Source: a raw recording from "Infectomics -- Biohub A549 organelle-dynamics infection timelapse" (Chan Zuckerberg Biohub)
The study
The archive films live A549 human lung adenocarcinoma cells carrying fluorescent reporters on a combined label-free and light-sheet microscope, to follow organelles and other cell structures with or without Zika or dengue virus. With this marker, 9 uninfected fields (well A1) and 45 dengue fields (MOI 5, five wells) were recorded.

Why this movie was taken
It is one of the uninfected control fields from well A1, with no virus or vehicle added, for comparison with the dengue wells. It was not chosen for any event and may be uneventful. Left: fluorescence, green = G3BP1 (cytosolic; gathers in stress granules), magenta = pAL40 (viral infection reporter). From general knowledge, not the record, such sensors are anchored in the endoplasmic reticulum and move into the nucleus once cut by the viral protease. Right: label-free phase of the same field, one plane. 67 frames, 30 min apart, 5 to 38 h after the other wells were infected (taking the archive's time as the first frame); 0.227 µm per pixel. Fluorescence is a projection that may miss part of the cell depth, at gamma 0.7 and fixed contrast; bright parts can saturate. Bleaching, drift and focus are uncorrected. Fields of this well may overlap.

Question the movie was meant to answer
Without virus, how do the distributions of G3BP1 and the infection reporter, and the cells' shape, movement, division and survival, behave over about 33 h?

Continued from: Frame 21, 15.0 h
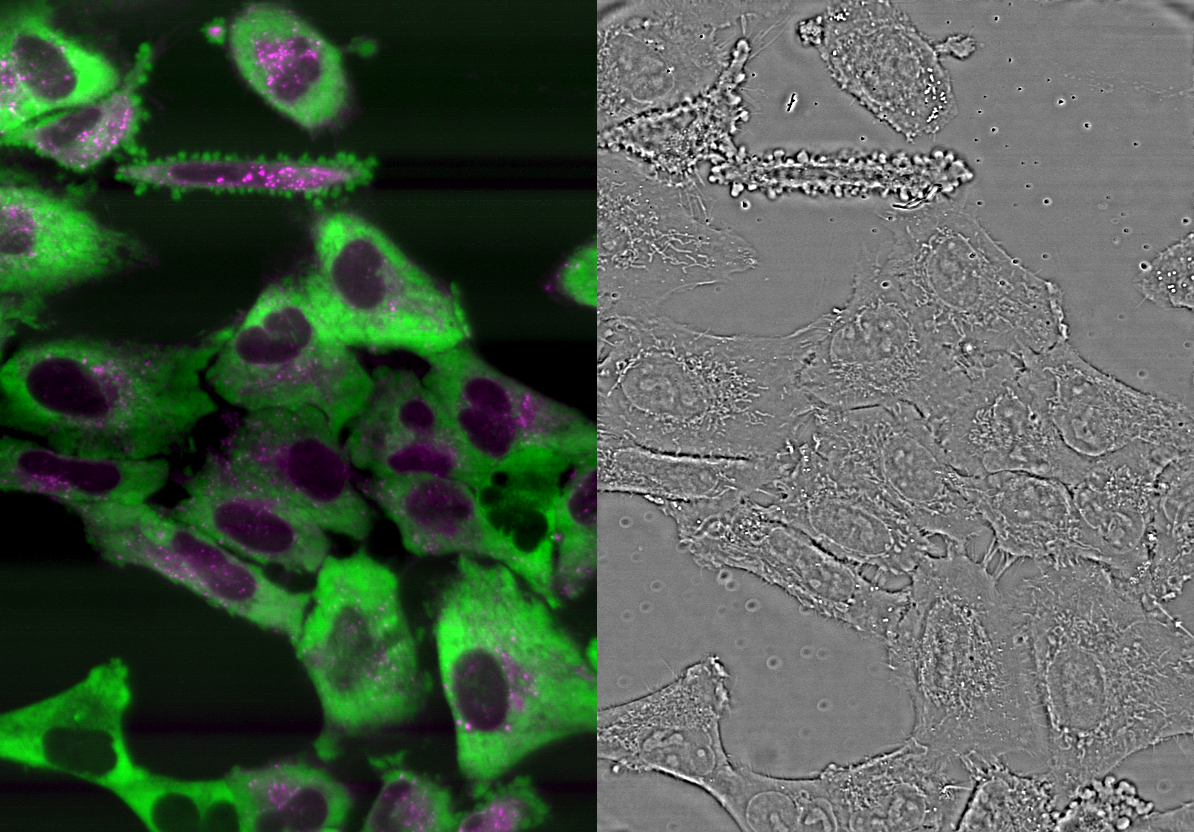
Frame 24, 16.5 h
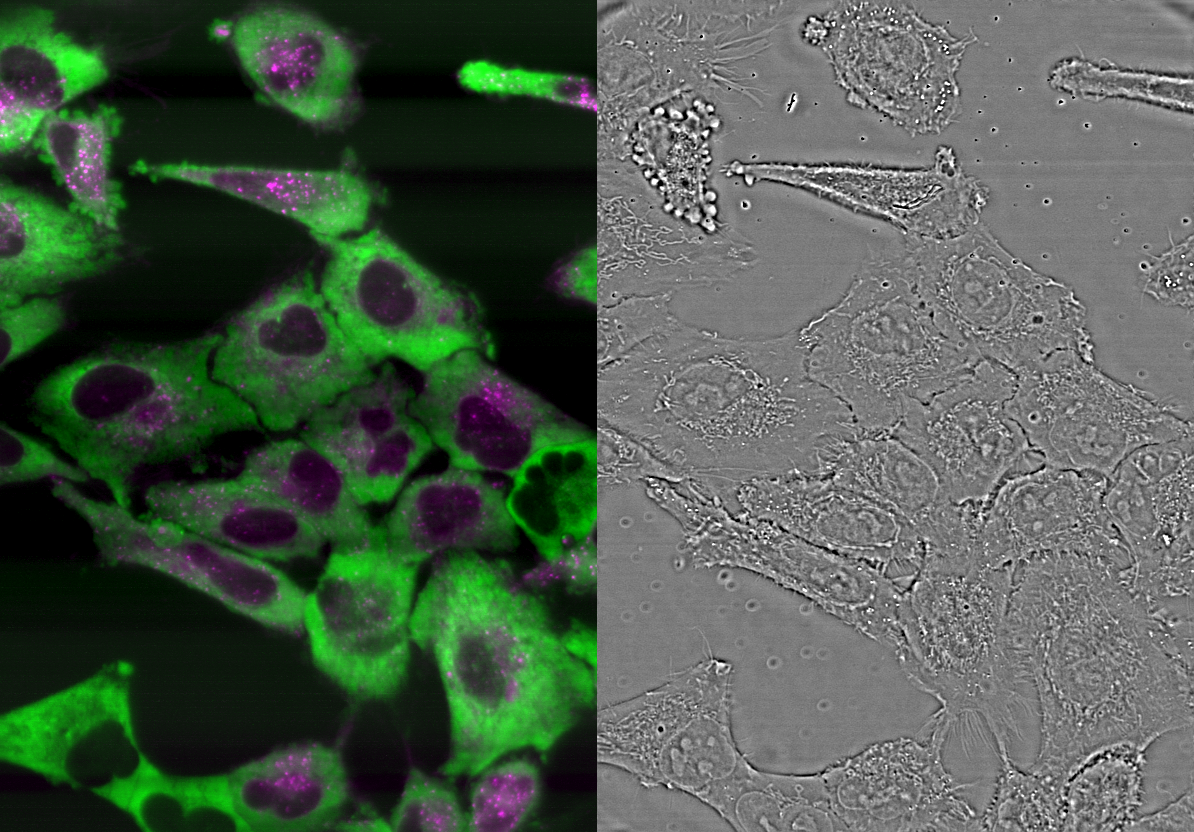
The upper spindle-shaped cell changes its mode of movement. By 16.0 h it has pulled its rear in to a compact, blebbed body on a thin tether; by 16.5 h it has lost most blebs, lengthened again along that track and spread a broad front against the upper central cell. This fits adhesion and actin-driven protrusion replacing bleb-dominated contractility, and further supports survival. Its former neighbour at the upper left stays compact and blebbed, while another elongated cell advances into the upper right.

The lower-right cell keeps its cluster of rounded lobes, so brief squeezing is unlikely; a multilobed nucleus remains plausible, vacuoles less so. The central cell's two nuclear bodies stay close while turning, and one becomes notched, consistent with a linked, deformable nucleus.

Two bright cells below the group show hazier nuclear exclusion of G3BP1 by 16.5 h. Overlying cytoplasm could cause this, or early envelope breakdown in the larger one. Neither stress granules nor nuclear pAL40 filling is clear.

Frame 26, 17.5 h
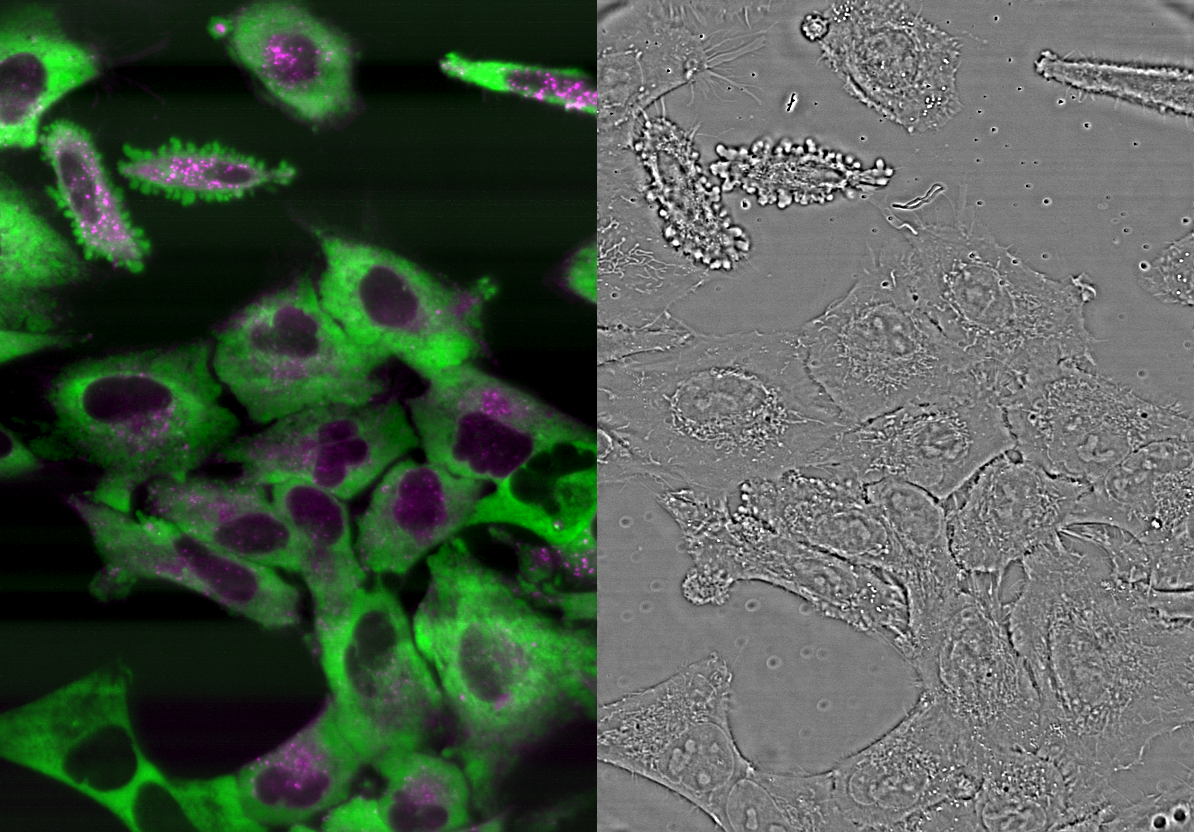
The upper spindle-shaped cell reverses after touching the upper central cell. By 17.0 h it has withdrawn its broad front, shortened and covered itself in blebs; by 17.5 h it has moved back toward its former neighbour. This fits contact inhibition of locomotion, in which contact shuts down protrusion and raises contractility, although spontaneous repolarisation is possible. That neighbour smooths and spreads by 17.0 h, then blebs again while staying elongated, so blebbing switches within half an hour.

The smaller bright cell below the group spreads downward, and its G3BP1-excluding nucleus becomes distinct again. Overlying cytoplasm therefore explains its earlier haze better; the larger cell also stays flat, so the suggested envelope breakdown is not supported.

The central cell's nuclear bodies draw into a tight lobed cluster as it elongates, favouring one deformable, lobed nucleus. The lower-right cell keeps its lobes while extending leftward. G3BP1 stays diffuse, and pAL40 shows no clear nuclear filling.

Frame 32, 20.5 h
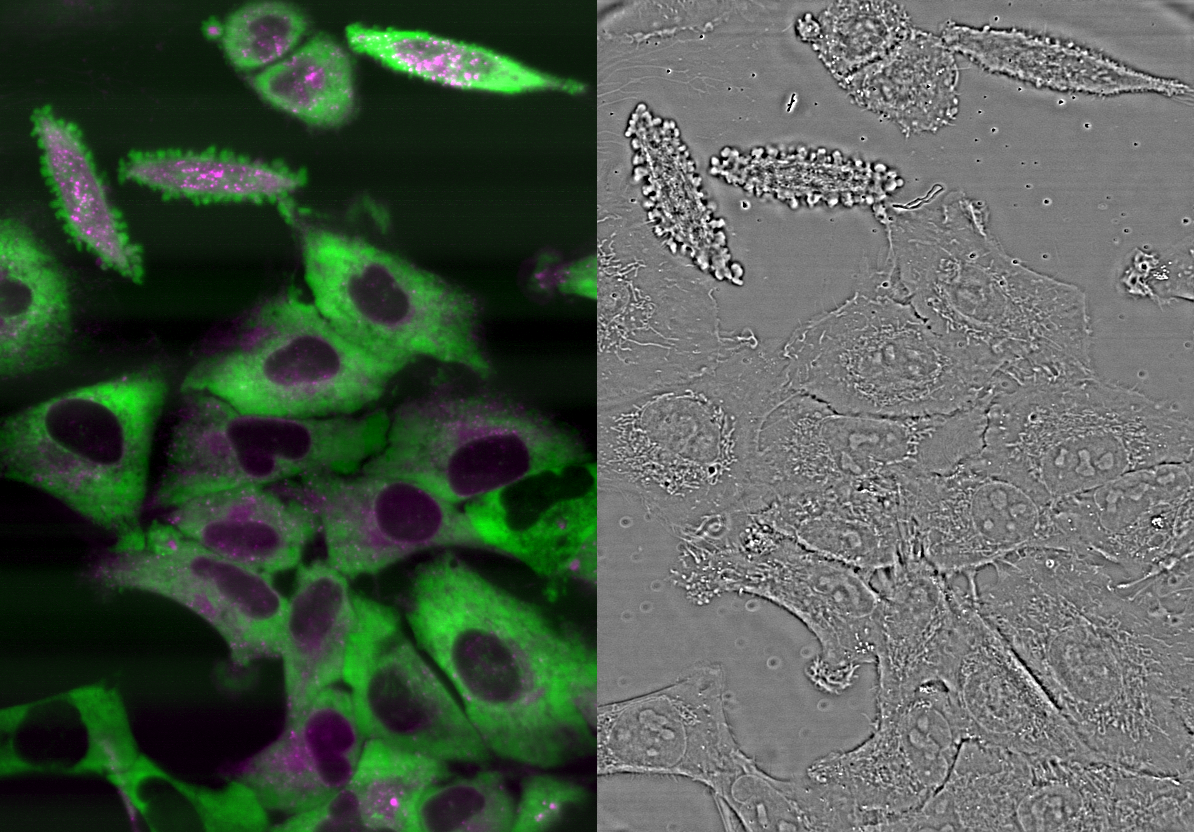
The small cell at the top completes mitosis. It has rounded up on retraction fibres by 19.0 h and has become two daughters by 20.0 h; at 20.5 h they lie side by side with G3BP1-excluding nuclei and inherited pAL40 puncta. Its dimming while rounded probably reflects cell height beyond the imaged depth, not G3BP1 loss.

The central cell's lobed nucleus merges into one smooth heart shape by 19.0 h without division. This shows a single, reversibly deformed nucleus rather than two separate ones. The cleft nucleus of the lower of the two upper central cells likewise rounds to an oval by 20.0 h, as if the indenting forces relaxed, while its upper neighbour's nucleus becomes slightly notched.

A wedge-shaped cell slides down between its neighbours from 18.0 h, opening gaps spanned by thin tethers, while a cell to its left pushes a ruffled process into free space. The two upper blebbed cells stay alive and elongate while blebbing throughout.

G3BP1 stays diffuse and pAL40 fills no interphase nucleus.

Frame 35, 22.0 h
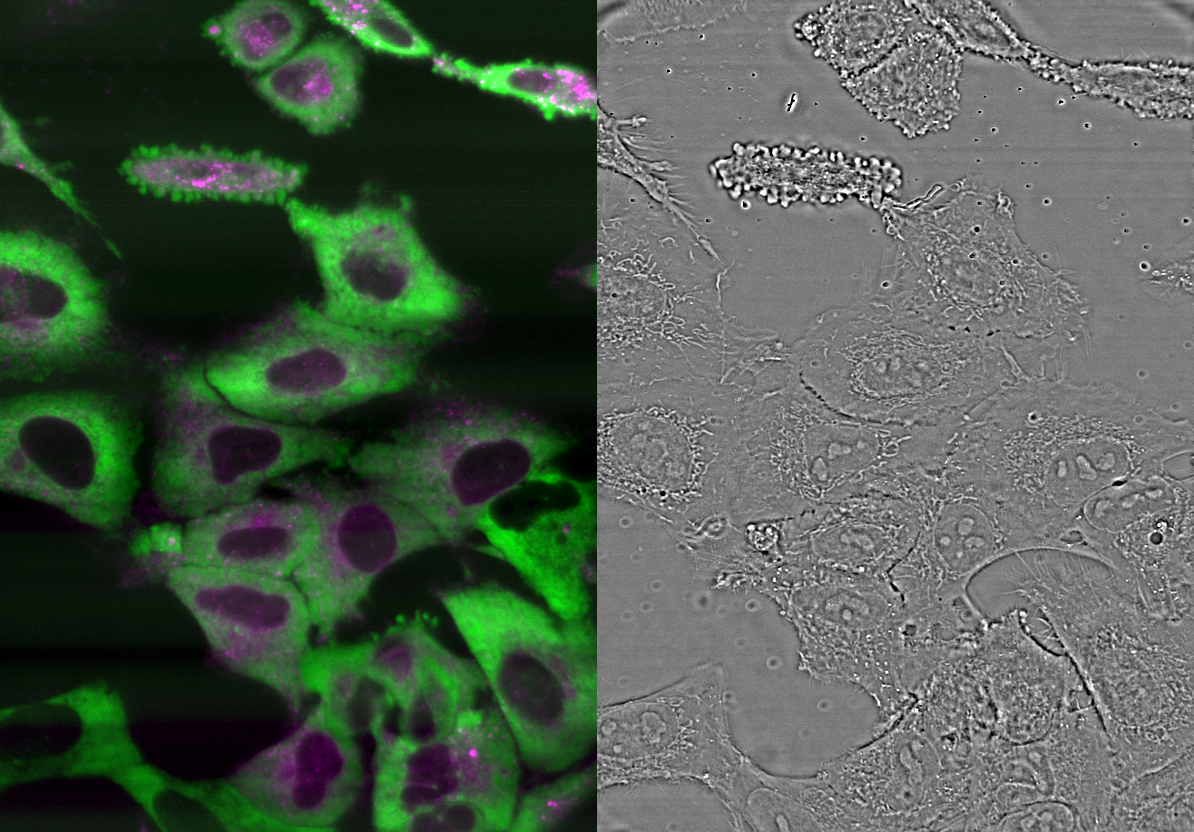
The upper-left blebbed cell switches from bleb-dominated contractility to fast migration. By 21.0 h its blebs are gone and it is smooth and angular; it then stretches toward the left edge, and by 22.0 h only a tapering tail on retraction fibres remains in view. Its former neighbour stays blebbed and nearly stationary under the same conditions, so these states reflect each cell's own contractility and adhesion.

In the lower group, the wedge-shaped cell detaches from the cells above and shortens, leaving a widening gap with smooth, curved borders, as edges under tension would form. The cell beneath it contracts by 21.0 h and loses its nucleus, G3BP1 filling it except for a faint irregular patch, probably chromosomes; by 22.0 h two small, hazy nuclear regions lie there. Mitosis is likely, but overlapping cells hide the division.

At the top, an elongated cell enters along its neighbour's tail. The topmost of the upper central cells has a notched nucleus beside small G3BP1-free bodies, probably vacuoles or other organelles that indent it. G3BP1 forms no stress granules, and pAL40 shows no clear nuclear filling.

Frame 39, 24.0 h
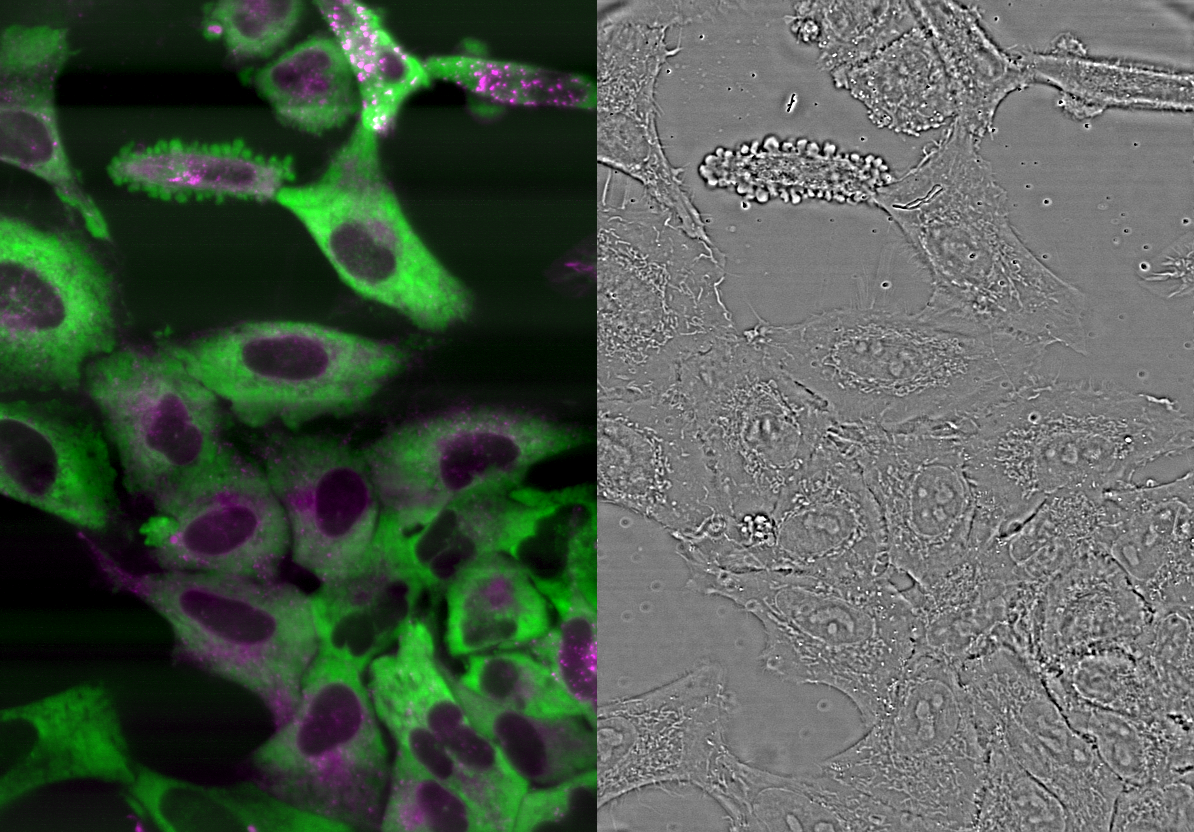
The large, flat cell bordering the gap in the lower group divides within about an hour of rounding. It still has a nucleus, now hazier, at 22.5 h; at 23.0 h it is a smooth oval on retraction fibres, with G3BP1 throughout except for an irregular central zone, almost certainly condensed chromosomes. By 23.5 h two daughters lie there, and by 24.0 h they are spreading and again excluding G3BP1 from their nuclei. The wedge-shaped cell does not divide: it keeps an intact nucleus and slides down beside them.

The mitosis suspected beside it at 22.0 h is now well supported: two bright cells with lobed nuclei separate by 23.0 h. One pushes a ruffled front into the gap, helping close it. Their lobes may reflect uneven nuclear reassembly after division, though crowding could also deform them.

The upper central cell peels off the cell below, elongates, and meets a migrating, pAL40-rich cell by 24.0 h. The upper-left migrant spreads back into view, so its departure was temporary.

G3BP1 forms no clear stress granules. In a pAL40-rich cell at the right edge, bright puncta lie over and beside a nucleus outlined by a pAL40 rim, as an ER-membrane sensor would outline the envelope; its interior shows no clear filling, so this looks like superposition rather than nuclear entry.

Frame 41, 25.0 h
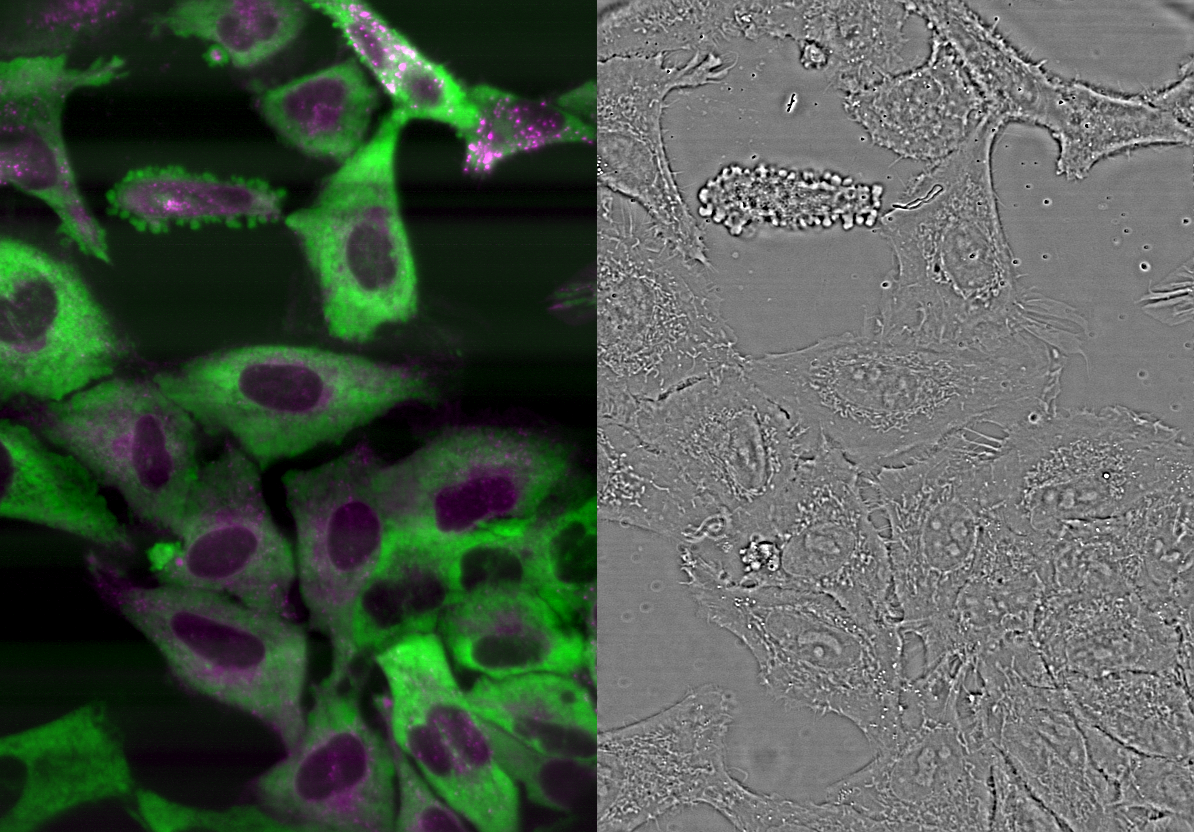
The upper central cell is contracting and re-polarising rather than simply migrating. It keeps its lower-right extension through 24.5 h, then withdraws it by 25.0 h, leaving retraction fibres on the substrate while its nucleus turns along the new cell axis. Release of adhesions at that end, with actomyosin pulling the cytoplasm in, would explain this.

The pAL40-rich cell it met bunches up at 24.5 h, then elongates toward the neighbour on its right. That neighbour also shortens before spreading a blunt, pAL40-filled foot. Two G3BP1-poor regions now lie within the first cell's outline, so it may have two nuclei, a lobed one or an overlapping neighbour.

In the central group, a small gap lengthens into a cleft between two cells, suggesting weak or yielding junctions. The upper-left cell extends a thin process that broadens into a fingered front.

The blebbed cell stays in place relative to its neighbours and intact. The pAL40-punctate cell at the right edge still shows a rim-outlined nucleus at 24.5 h, its interior no brighter than the surrounding cytoplasm, before most of it leaves view; that argues against nuclear entry. G3BP1 forms no clear stress granules.

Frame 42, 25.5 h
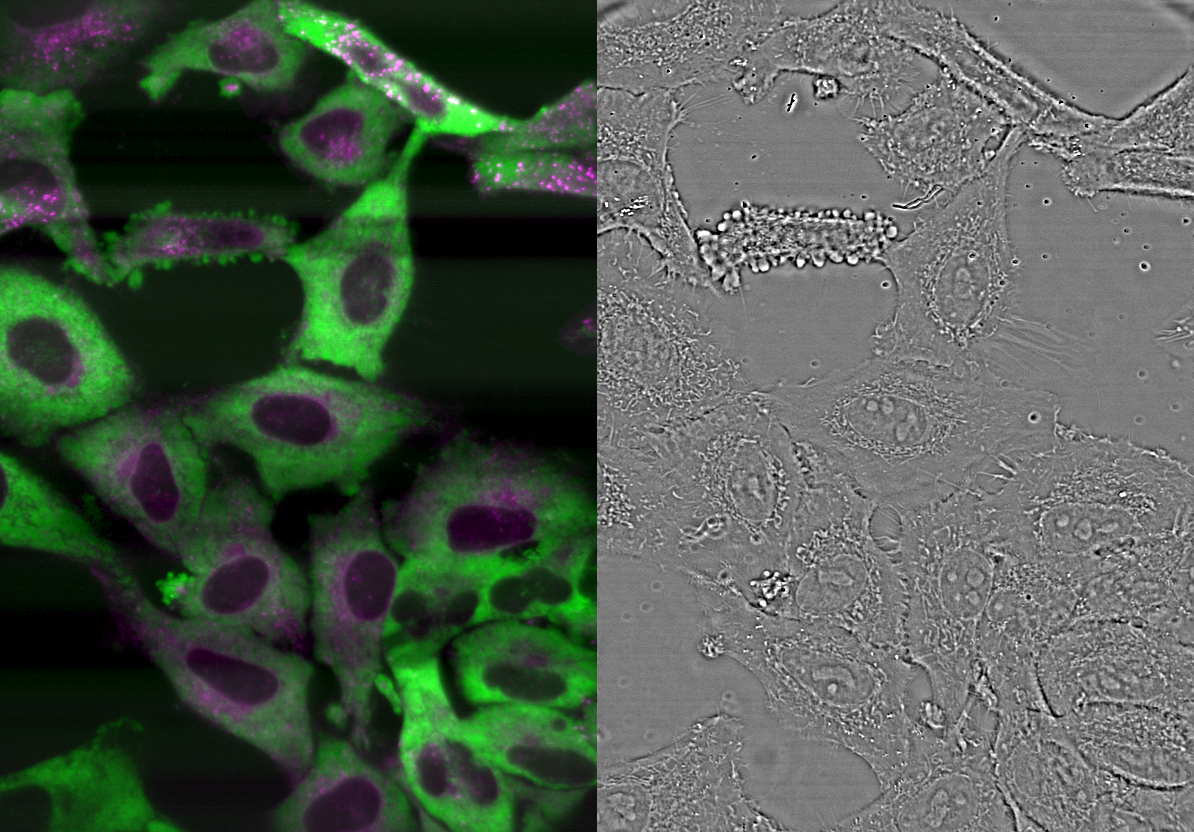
The upper central cell continues to re-polarise. Its link toward the pAL40-rich cell narrows to a thin neck while its lower end spreads leftward in a blunt front, leaving retraction fibres on its opposite side. The left margin between its two attached corners becomes a smooth inward arc, as expected when actomyosin tension pulls an edge taut between adhesions. Because the whole field shifts together, only such relative changes count as movement.

The blebbed cell now extends its left end to the tail of the upper-left cell, while its other end meets the upper central cell; it remains intact, with its blebs and nuclear outline. The upper-left cell withdraws the fingered front it had just made, as the top cell sends a process toward the same space. Contact inhibition may explain this, though the touch itself was not seen.

The pAL40-rich cell stretches thinner, and the cleft in the central group widens at its upper end. G3BP1 stays diffuse, and pAL40 does not clearly fill nuclei.

